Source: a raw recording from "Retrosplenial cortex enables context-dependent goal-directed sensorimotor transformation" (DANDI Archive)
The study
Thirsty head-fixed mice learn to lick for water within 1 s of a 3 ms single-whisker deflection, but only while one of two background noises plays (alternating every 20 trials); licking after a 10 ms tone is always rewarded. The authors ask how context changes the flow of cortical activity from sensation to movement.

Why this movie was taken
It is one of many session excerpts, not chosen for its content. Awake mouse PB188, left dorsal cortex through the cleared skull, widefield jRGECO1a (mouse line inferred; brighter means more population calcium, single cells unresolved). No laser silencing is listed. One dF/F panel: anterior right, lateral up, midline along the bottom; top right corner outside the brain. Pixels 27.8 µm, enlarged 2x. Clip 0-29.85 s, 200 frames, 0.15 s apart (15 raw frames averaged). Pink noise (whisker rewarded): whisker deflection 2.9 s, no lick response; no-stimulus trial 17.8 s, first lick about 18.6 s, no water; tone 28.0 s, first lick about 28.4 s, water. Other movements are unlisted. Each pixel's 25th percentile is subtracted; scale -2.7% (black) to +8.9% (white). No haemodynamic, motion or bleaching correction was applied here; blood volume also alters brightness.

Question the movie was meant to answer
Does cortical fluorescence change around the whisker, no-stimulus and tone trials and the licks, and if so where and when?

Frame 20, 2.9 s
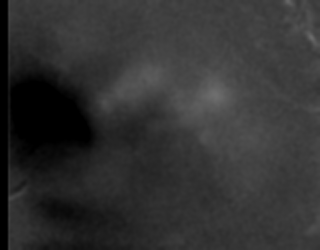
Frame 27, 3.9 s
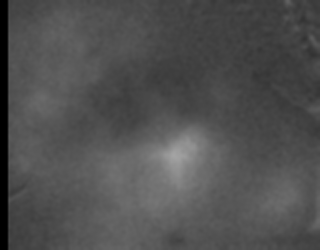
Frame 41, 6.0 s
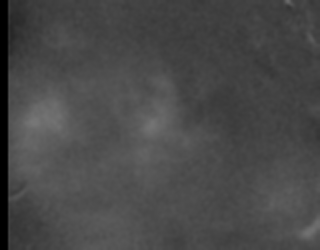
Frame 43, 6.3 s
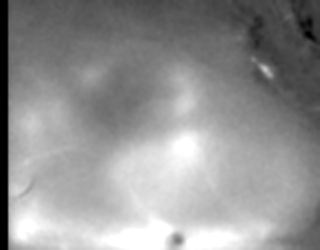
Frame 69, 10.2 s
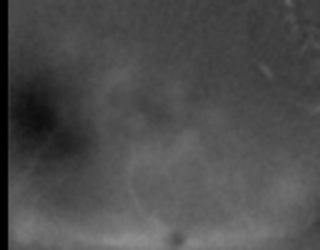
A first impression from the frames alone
One posterior territory, with a similar border, switches between bright and dark. The sharply bordered bright area at 12.8 s and the diffuse bright area at 23.9 s occupy roughly the same posterior territory as the black ovals at 2.5-2.9 s, 21.3 s and 24.6 s. Within about 0.7 s (23.9 to 24.6 s) the territory goes from mildly active to below the display floor, while nearby somatosensory foci stay active. A similar outline in both polarities suggests a functional module switched as a unit, rather than a wave passing through or a lighting change. The dark area also varies in extent (small oval at 24.6 s, much larger at 21.3 s), which could reflect retinotopic sub-regions, eye position, blinks or local off-periods.

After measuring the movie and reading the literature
Back of mouse cortex brightens and dims together
In awake mice, a patch at the back of the cortex, probably visual cortex, repeatedly brightens and darkens largely as one area, but the change is graded and looks like ordinary ongoing or light-driven activity rather than an on/off switch.

The tests that would settle the cause could not be run: no eye video, darkness, retinotopic map, spiking or second channel was supplied.

A territory at the back of the left cortex, where visual cortex should lie, does brighten and darken. The main movie holds 6 dark events of 0.3-1.5 s (30 of 200 frames). The signal falls from +6% to the display floor within 0.75 s at 1.05-1.8 s, while foci in somatosensory cortex stay bright in later events. Image drift was at most 0.2 pixels. Dark events recur in 3 of 3 other calcium movies without laser and in 0 of 1 tdTomato control. Blood, movement or lighting is therefore an unlikely main cause, though the control is another animal.

Bright and dark patches share a place. One unclipped dark frame overlaps the bright patches at 0.72-0.77, but across usable frames dark-bright overlap is 0.43, and the dark edge lies about 0.18 mm further forward. The hard black outline is partly display clipping, up to 95% of the territory, and the patch leaves the field on the left.

A module 'switched as a unit' is not shown. One pattern holds 83% of local variance, so the area is largely coherent. But its level is unimodal, one darkening builds up unevenly, and 2 of 6 events contain a one-frame rebound. Surrogates that keep only spatial covariance reached the main movie's overlap in 3 of 12 runs. Against this reading, they did so in 9, 1 and 0 of 12 for the other three movies, so outlines there may be more alike than covariance alone predicts.

The best account is ongoing activity of visual cortex. Spontaneous 5-Hz bouts of V1 with retrosplenial companions are known (PMC12894671), and widefield calcium follows 3-6 Hz spiking (PMC7758730). That rhythm is not shown here: averaging to 0.15 s limits frequency to 3.3 Hz and can alias 5 Hz, so the one-frame flicker may be partly a sampling product; there is no spectral peak, and midline coupling also appears in the control. Averaging, percentile subtraction and excerpting change depth and outline but could not create dips lasting several frames in one territory.

Visible light is a serious rival. In the laser movie 21 of 25 dark frames fall within three off-brain laser seconds, so that movie does not count as a spontaneous repeat. No laser is listed for the main movie.

The parts of the source paper searched do not describe this; its seeds omit visual cortex. What remains new is a calcium example in a whisker task: a new case of a known kind.

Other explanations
1) Module switched on/off as a unit (first reader), about 8%. For: PC1 83%, shared place, overlap above surrogates in 1 of 4 movies. Against: unimodal level in the main movie, surrogates match there, uneven build-up at 9.6-10.05 s.
2) Visible light, blink or eye position changing visual drive, about 30%. For: in the laser movie the ROI goes from +1.6, +0.8, +3.5% before to -1.7, -0.3, -2.2% during three off-brain laser seconds; 5, 6 and 10 of 10 frames are dark. The mouse may see the light. The one on-brain trial (with a lick) has 0 of 10. Against as the sole cause: 19 events in three non-laser movies and no laser listed in the main one. Key test missing: eyelid/pupil video or darkness; not available here.
3) Local off-period (silence), about 15%, overlapping the above. For: dark events up to 1.5 s. Against: low calcium does not show silence; clipping hides the trough.
4) Blood, motion, lighting or bleaching as main cause, <5%. Against: drift <=0.2 px, falls of about 4% in 0.15 s confined to one territory, no such dips in tdTomato. Caveat: the control is another mouse, not a second channel.
5) Preparation for movement: 5 of 7 global brightenings in the main movie follow a dip within about 0.9 s (base 0.30), but 0 of 4, 1 of 5 and 1 of 5 elsewhere. Not general.

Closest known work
PMC12894671 (opened), nearest: widefield voltage imaging in awake mice; spontaneous 5-Hz bouts in V1 (median 540 ms), evoked cycles with depolarisation then hyperpolarisation of the whole V1 pyramidal population, similar oscillations in retrosplenial cortex. Same: territory, both polarities, short bouts. Differs: voltage, haemodynamic correction, identified V1, fast sampling; rhythm not resolved here. Left as new: only that a comparable territory shows dips in jRGECO1a calcium during a whisker task, and an outline comparison.
PMC7758730 (opened): widefield GCaMP with Neuropixels; V1 fluorescence reports spiking, 3-6 Hz power higher before Misses, muscimol cuts it to 18.7%. Differs: power analysis, state changes mainly global.
PMC8018737 (opened): patch recordings of evoked 5-Hz V1 oscillations; cites spontaneous 3-5 Hz (Einstein 2017, not opened).
PMC6510533 (opened): large area-specific ongoing widefield fluctuations. Differs: bilateral comparison.
PMC9534749 (abstract only): saccade responses in mouse V1; lead for the eye rival. PMC5550430 (abstract only): V1 seizures as standing waves; pathological.

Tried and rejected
Two-state switch (unimodal; surrogates match in the main movie but not in all movies). Movement-preparatory dip (does not repeat). Midline coupling as proof of a visual-retrosplenial rhythm (0.18-0.56 in calcium, control 0.35). Spectral test for 3-5 Hz (no clear peak; sampling inadequate). Posterior-anterior negative fast correlation (-0.32 to -0.59; control -0.40), probably from subtracting the frame median. Half-maximum masks on clipped frames, replaced by unclipped frames and edges. Laser movie as a repeat of spontaneous dips: withdrawn. Checks ended in script errors; a check is the rerun.

